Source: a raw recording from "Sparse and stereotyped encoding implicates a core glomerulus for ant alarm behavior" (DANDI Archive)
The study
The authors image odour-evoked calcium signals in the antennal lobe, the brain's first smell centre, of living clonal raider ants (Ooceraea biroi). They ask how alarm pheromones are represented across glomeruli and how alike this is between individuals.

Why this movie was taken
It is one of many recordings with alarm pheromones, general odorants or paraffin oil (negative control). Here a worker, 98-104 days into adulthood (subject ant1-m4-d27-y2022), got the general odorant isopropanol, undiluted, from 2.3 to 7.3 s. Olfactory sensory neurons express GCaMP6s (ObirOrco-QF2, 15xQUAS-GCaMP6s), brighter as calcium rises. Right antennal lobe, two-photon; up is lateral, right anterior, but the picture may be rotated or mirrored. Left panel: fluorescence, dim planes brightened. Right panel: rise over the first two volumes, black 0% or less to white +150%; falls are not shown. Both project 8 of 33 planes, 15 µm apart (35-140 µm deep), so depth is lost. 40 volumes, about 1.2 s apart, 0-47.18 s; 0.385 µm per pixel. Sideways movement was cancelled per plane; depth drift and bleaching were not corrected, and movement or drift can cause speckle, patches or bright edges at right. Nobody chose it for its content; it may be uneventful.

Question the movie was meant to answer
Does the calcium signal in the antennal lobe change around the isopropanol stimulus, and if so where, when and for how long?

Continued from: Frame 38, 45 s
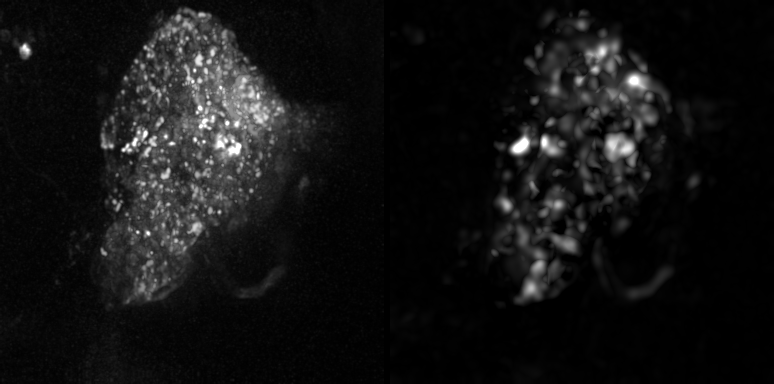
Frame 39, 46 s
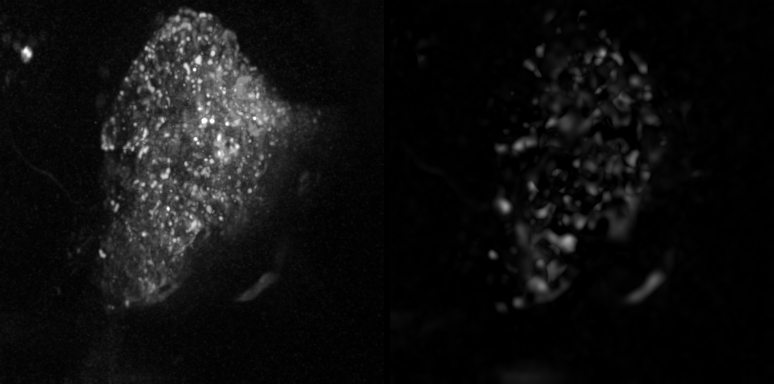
The brain springs partway back about 39 s after isopropanol ended, and most of the apparent activity in the sensory axons falls away within one volume. The broad hook beyond the lobe contracts to an oblique rod and the thin fibre past the opposite edge reappears. The strongest rise, on the edge facing the isolated body, shrinks to a modest smear as its bright terminal cluster disperses, and the broad mid-lobe rise breaks up with its cluster. Calcium clearance alone would dim these terminals without rearranging them, so the displacement reading at 45 s holds.

The return is incomplete: the rod is still raised, and a new diffuse rise appears in the dimmer tissue beside the notch. A compact patch further down the same edge and another near the notch keep their places. Spontaneous calcium in a few terminals is possible, but a residual depth offset could also hold them up.

Nothing in these late volumes is tied to isopropanol. The edge patch of 5-16 s remains the only rise whose time course separates from the lobe's movements.

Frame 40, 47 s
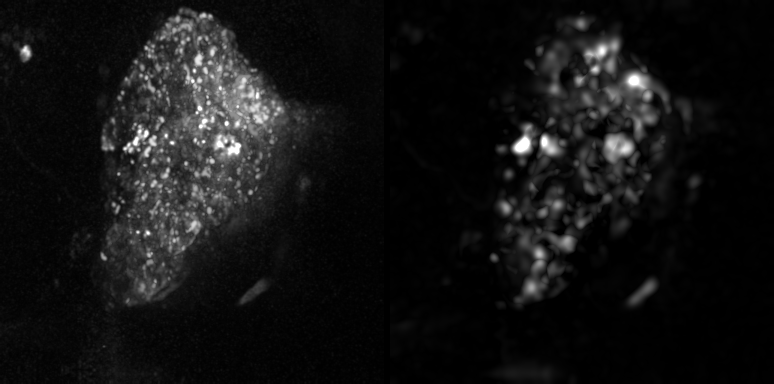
The brain is displaced once more about 40 s after isopropanol ended, so the recording closes with apparent activity across the sensory axons that is again mostly different tissue entering the planes. The thin fibre beyond the edge nearly vanishes, and bright terminals reassemble on the edge facing the isolated body and in the mid-lobe cluster. The strongest rises overlie these terminals, at sites that also surged at 45 s and fell at 46 s, as expected if the brain revisits a similar depth. Repeated calcium bursts in the same glomeruli remain possible, but would not explain the lost fibre. The strand stays a short rod instead of the 45 s hook, so it still tracks the lobe poorly.

The patch further down that edge and the one near the notch persist, but only as modest rises.

Overall, most of this trial's apparent activity is motion, with one probable exception. The edge patch that rose about 2.5 s after odour onset, peaked at 11 s and decayed to baseline by 21 s gains only about 10% in this last large shift, so lingering calcium in one or a few glomeruli explains it better than depth does. The 7 s ring was probably a displaced rim, and a weak or brief response elsewhere could have been masked.

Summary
Each olfactory sensory neuron sends its axon into the antennal lobe, where, as in other insects, an odour is probably read out as a combination of active glomeruli. GCaMP6s here reports calcium mainly in those axon terminals. At 0 s they showed resting fluorescence, with puncta and some ring-like groups. From about 2 s, as isopropanol came on, rises scattered across the lobe while the resting anatomy changed, so the brain had probably shifted in depth; paraffin oil alone gave a similar change at the same moment in this ant. One compact patch, about 8 µm across on the edge facing the isolated body, behaved differently: it appeared at 5 s, reached about 40% above baseline at 11 s, and decayed to baseline by 21 s. A central ring was sharpest at 7 s and broke up by 8 s. Long after the odour, widespread rises returned at 15, 17-18, 25, 28-29, 42, 45 and 47 s, mostly as terminals were rearranged, and collapsed as earlier anatomy returned, except at 47 s, when the recording ended. Most apparent activity was therefore probably mechanical, although real calcium changes could be hidden within it.

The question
Probably yes, but only in a small area. The best candidate response is the edge patch, one or a few glomeruli, raised from about 2.5 s after odour onset until roughly 10 s after offset. It did not come back in later volumes with similar anatomy, gained at most about 10% in the largest late shifts, and had no counterpart at that site in this ant's paraffin oil trial. A weaker neighbouring patch had a similar course. A slow local displacement still cannot be excluded from one trial. The 7 s ring is a poor candidate: its site was faintly raised before the odour, and similar rings appeared there at 17 and 39 s without odour. No lobe-wide response can be separated from motion, and a weak, brief or decreasing one could be masked. The quiet lobe at 31 s argues only weakly against a lasting response, since overall fluorescence had by then fallen by more than 10%. A small response would fit earlier work in this species, where lobe-wide isopropanol responses were far weaker in workers about 60 days old than in young ones [PMC11265976].

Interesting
1. The brain seems to jump between a few recurring depths: similar terminal clusters return at 25, 28, 45 and 47 s, and some of the same clusters surge in the paraffin oil trial. Muscle, gut or haemolymph movements could drive this. I am fairly sure of the displacement but unsure of its cause. Aligning all 33 planes in depth while filming the body would test it, and repeated odour, oil and no-puff trials would show whether the 2 s shift was a flinch at the puff.

2. Some terminals form rings around dark cores, visible at 0 s. Sensory input may concentrate on glomerular rims, leaving cores to other neurites. I am moderately sure of the rings, less of this meaning, because depths are stacked. Single planes with a presynaptic marker and labelled projection neurons would test it.

3. The strand and isolated body beyond the lobe change independently of it: the strand went from a V to a rod between 0 and 1 s and brightened at 24 s while the lobe was quiet, and the isolated body lay about 7 µm from its usual place at 31 s. They could be separately anchored muscle, trachea or nerve. I am fairly sure of the independence, but their identity is a guess. Ants without GCaMP6s would reveal autofluorescence, and tissue stains would identify them.

